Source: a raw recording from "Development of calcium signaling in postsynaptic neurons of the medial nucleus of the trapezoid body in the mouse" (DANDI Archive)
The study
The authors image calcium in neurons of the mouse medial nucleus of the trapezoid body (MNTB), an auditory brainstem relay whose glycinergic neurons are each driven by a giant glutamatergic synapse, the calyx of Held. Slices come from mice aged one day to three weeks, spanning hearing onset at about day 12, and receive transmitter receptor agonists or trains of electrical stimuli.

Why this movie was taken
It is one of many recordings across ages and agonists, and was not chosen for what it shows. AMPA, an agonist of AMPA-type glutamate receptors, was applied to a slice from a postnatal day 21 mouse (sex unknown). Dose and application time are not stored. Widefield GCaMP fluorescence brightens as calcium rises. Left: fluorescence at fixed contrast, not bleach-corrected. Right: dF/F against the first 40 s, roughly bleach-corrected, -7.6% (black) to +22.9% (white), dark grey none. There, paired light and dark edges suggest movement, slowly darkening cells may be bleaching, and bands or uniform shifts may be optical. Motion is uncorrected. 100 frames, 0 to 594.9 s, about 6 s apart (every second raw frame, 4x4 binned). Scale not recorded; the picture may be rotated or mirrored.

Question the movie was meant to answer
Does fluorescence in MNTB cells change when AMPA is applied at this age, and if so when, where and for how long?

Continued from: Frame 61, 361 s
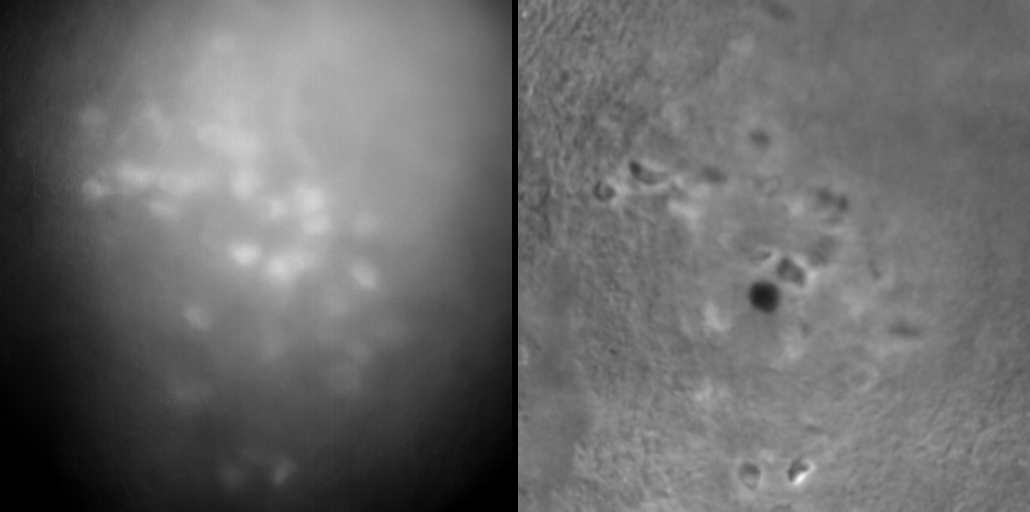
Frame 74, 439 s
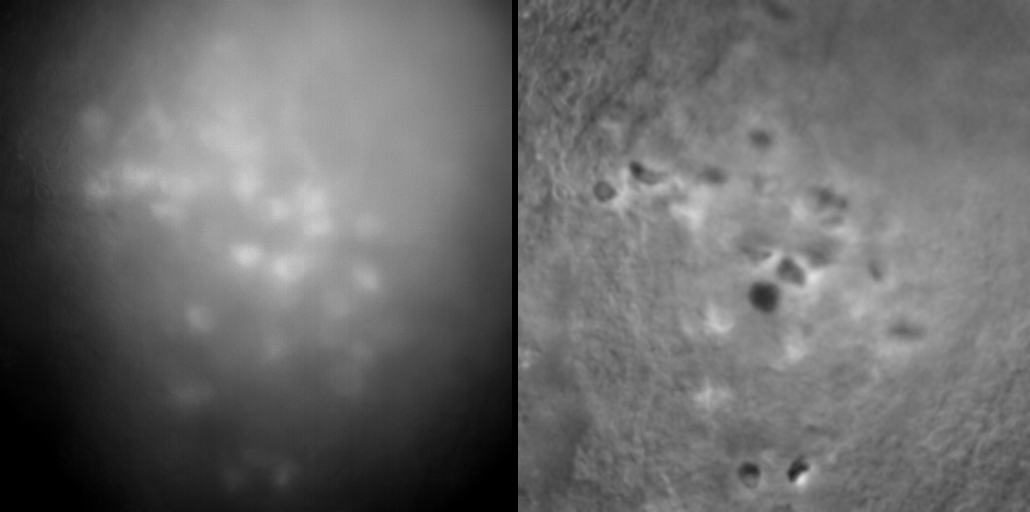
The MNTB neurons show little further calcium recovery and no clear second response. The bright cell below the cluster and the inner elongated row still slightly exceed their pre-response contrast at 439 s, over four minutes after the response began, also when followed through the slice's movement. Slow clearance or continuing entry could sustain this. However, dim cells gained contrast before AMPA acted, and a faint patch with almost no abrupt response keeps gaining it now, so a slow depth drift explains the late remainder at least as well. The diffuse lift over the cluster has almost gone.

Both set-apart cells lose contrast steadily through this interval, and the rounder one is now largely a deficit. Their fine detail also softens, so they are probably leaving focus, with bleaching or GCaMP loss possible. At 439 s the whole slice jumps sideways by a small fraction of a cell, which makes their dark edges and the fading of a pale arc on the far flank look more sudden.

The cluster's middle lifts between 427 and 439 s while tissue above and below stays dim. Areas without cells share this across the whole width of the field, so it is probably optical. The emptied rounded soma lightens with that lift, not by recovering.

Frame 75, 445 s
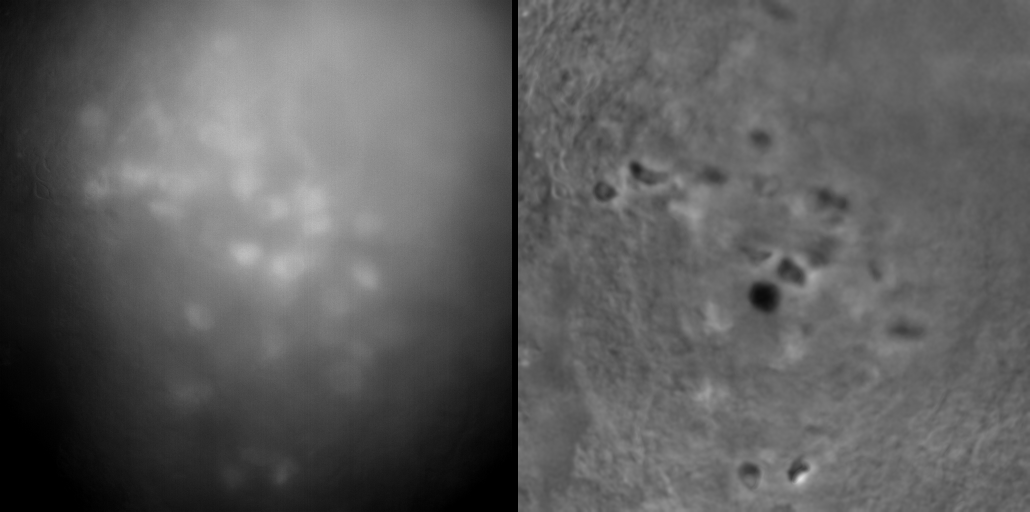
The MNTB neurons show no new calcium response over these 6 s, and the abrupt dimming of the cluster is probably not calcium clearance. The middle of the field loses the lift it gained by 439 s, and responders, dark somata and cell-free areas fall together. Such a quick reversal favours an optical cause over neuropil calcium. The bright cell below the cluster and the inner elongated row still exceed their surroundings, with slightly less contrast, which could be slow recovery or a small shift in position.

The vacated rounded soma looks much darker, but the tissue around it falls by a similar amount, so it has not lost more signal of its own.

The two set-apart cells instead lighten slightly while the field does not. The slice springs back from its jump at the same moment, so movement explains this change better than calcium, and bleaching or GCaMP loss would not reverse within 6 s.

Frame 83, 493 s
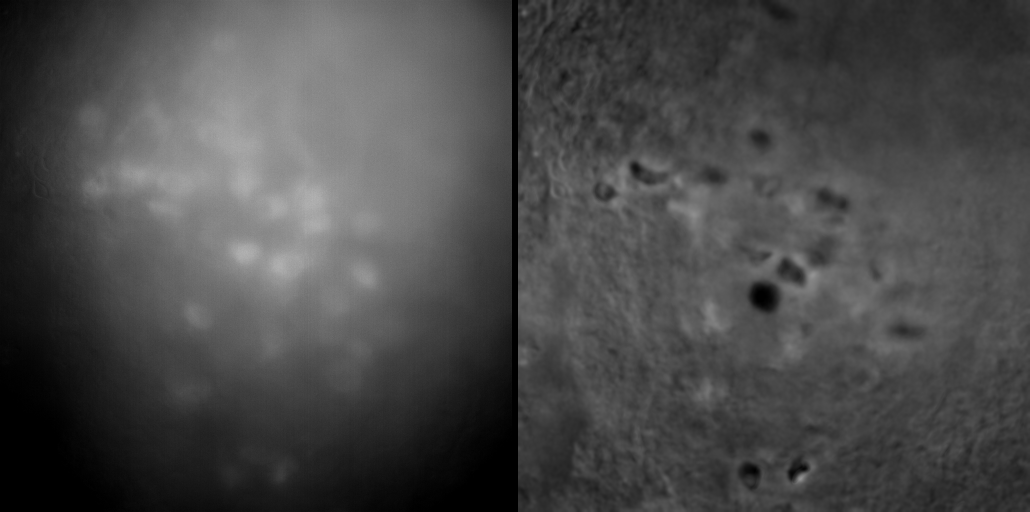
The MNTB neurons hold their mixed state to 493 s, with no second response and no clear further recovery. More than five minutes after the response began, the cell below the cluster, one far-flank cell and the inner elongated row keep much the same small excess over nearby tissue. Calcium clearance has therefore either nearly stalled against continued entry, or little of the remaining contrast is calcium and the rest is a slow change of focus and bleaching. The second is more likely, because the same steady remainder appears in a dim patch that hardly responded.

The rounded central soma is still missing from the raw fluorescence, and its place has stayed level with the surrounding glow for about four minutes. A loss this complete and stable fits emptied GCaMP much better than a brief calcium undershoot or a drifting focus.

Tissue above and below the cluster dims abruptly between 487 and 493 s, cell-free areas included, so it is probably optical. The set-apart cells darken with it, which gives no evidence of a separate calcium fall.

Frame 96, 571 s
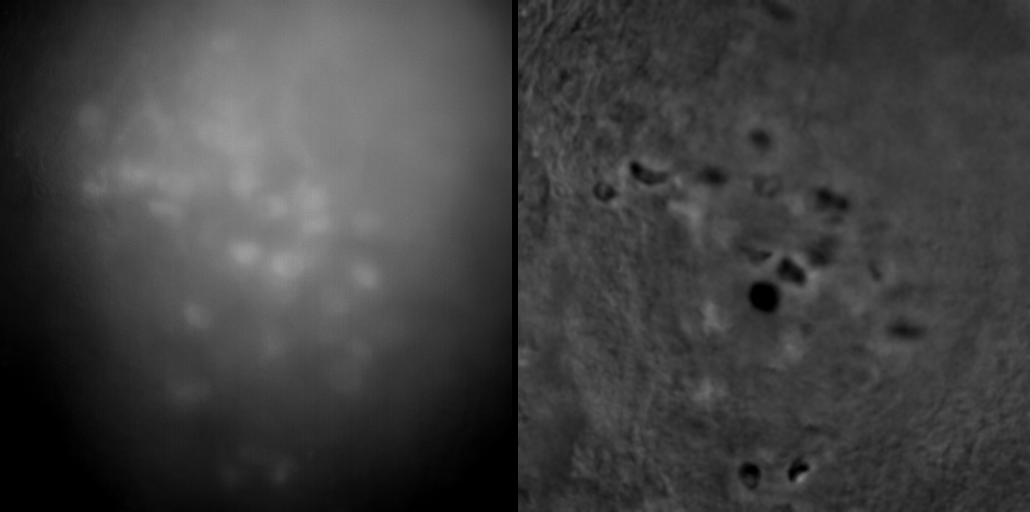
The MNTB neurons show no second calcium response and little further recovery to 571 s, about six and a half minutes after most responders joined. The cell below the cluster, one fainter far-flank cell and the inner elongated row still exceed their pre-response contrast by 1 to 2%, unchanged for more than a minute. A calcium rise held by residual AMPA current would need entry and removal to stay closely matched, so slow focus drift or uneven bleaching is a simpler source for most of this remainder. The other responders, including both set-apart cells, are at or below where they began.

The tissue brightens by 517 s, then dims gradually to 571 s, with responders, dark somata, set-apart cells and cell-free areas following together. This shared change is probably optical, with some uncorrected bleaching, and is not evidence of calcium clearance.

The rounded central soma stays absent. Its place reaches the lower limit of the dF/F display, but raw fluorescence there is well above its own limit and keeps the same level relative to nearby tissue, so no further loss is hidden.

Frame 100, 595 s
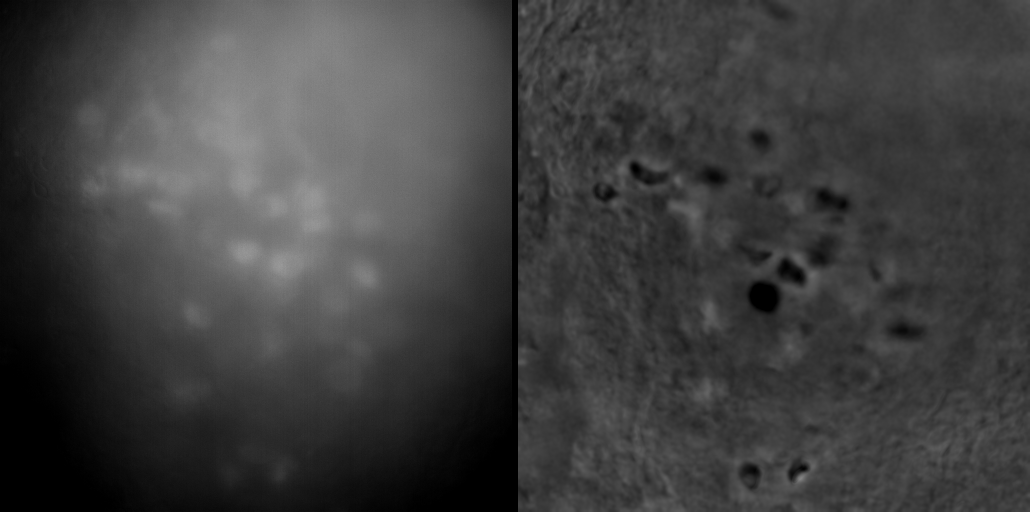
The MNTB neurons end the recording with no second calcium response and no clear further recovery. The cell below the cluster, one far-flank cell and the inner elongated row still slightly exceed nearby tissue at 595 s, almost seven minutes after most responders joined. The lower field lifts at 577 s and has dimmed again by 583 s. Cell-free areas and the set-apart cells share this lift, so it is probably optical rather than a brief calcium event.

The rounded central soma never reappears, which fits a cell that emptied its GCaMP between about 216 and 258 s and probably died.

Over the whole movie, a subset of neurons raised calcium from 168 s, mostly in one step at 174 to 180 s. A diffuse rise over the cluster, probably from out-of-focus cells and neuropil, carried the population signal to a peak at about 222 s. Some cells recovered within one to three minutes, and the diffuse rise faded by about seven. AMPA-receptor depolarisation is the probable cause, but without a stored application time the movie cannot confirm it. A small remainder in a few cells may be focus drift, and drift or signal loss could hide weak responses in the darkened somata.

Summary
MNTB principal neurons are glycinergic relay cells, each normally driven through AMPA receptors by one calyx of Held. Bath AMPA bypasses the calyx, depolarises the cell and can raise calcium through voltage-gated channels, NMDA receptors relieved of magnesium block if glutamate is present, or GluA2-lacking AMPA receptors.

Until about 162 s no neuron showed a convincing rise, while several initially bright somata faded and the slice drifted. Three small structures brightened at 168 s, then many somata rose nearly together at 174 to 180 s. A broad glow centred on the cluster followed, and the population signal peaked at about 222 s. It probably reports out-of-focus cells and neuropil, because it began with the somata, was weaker toward the field's margins and is absent in a DHPG recording from the same animal. Brief bands across the field were probably optical. Some far-flank cells recovered within one to two minutes, the set-apart cells by about 312 s, and the glow faded by about seven minutes. No second response followed.

At the peak, one rounded central soma lost its remaining visible signal, mostly within about 20 s, and never regained it, while its neighbours stayed in view. It probably ruptured and released its GCaMP.

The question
Yes for a change in fluorescence, although its link to AMPA is inferred. Somata below the cluster, on its far flank, along the elongated row and set apart from it brightened from 168 s, mostly at 174 to 180 s, in raw fluorescence and dF/F. The clearest cell went from about 8% to 12% above its surroundings in one 6 s step. Tissue among the somata rose about 14% from 162 s to 222 s, against about 5% in the upper corners.

The response lasted roughly one to three minutes in many cells and up to about seven minutes in the diffuse signal. A 1 to 2% excess in a few cells at 595 s survives when they are followed through sideways movement, but a patch with almost no abrupt response shows a similar drift, so it may be focus or bleaching. AMPA recordings from P14 and P7 animals also rise steeply between about 145 and 190 s, which suggests a shared application time. One other P21 recording rises more gradually and patchily, and in another movement hides the answer. Without an application time or vehicle control the cause is not proven, and the responding fraction is unknown.

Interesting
1. Several clear responders were faint at 0 s, while many initially bright somata gained little or darkened. Bright cells may have high resting calcium, poor health or a nearly saturated indicator, or simply bleach more or leave focus. Confidence is moderate for the pattern and low for the cause. A calcium-insensitive reference dye and a viability stain would help.

2. The rounded central soma faded slowly before the response, then vanished from raw fluorescence between about 216 and 258 s. Confidence is high for the loss and moderate for membrane rupture. AMPA may have triggered it, but a soma in the DHPG recording from the same animal vanished in much the same way, so slice damage may suffice. Propidium iodide, with and without AMPA, would test this.

3. Responders joined within about 12 to 18 s but differed afterwards: some far-flank cells declined from 186 s, while the cell below the cluster kept rising until about 222 s. Receptor desensitisation, density, firing or agonist access could differ. Confidence is moderate for the pattern and low for the cause. Local AMPA puffs in tetrodotoxin, with blockers of GluA2-lacking receptors, would separate these.

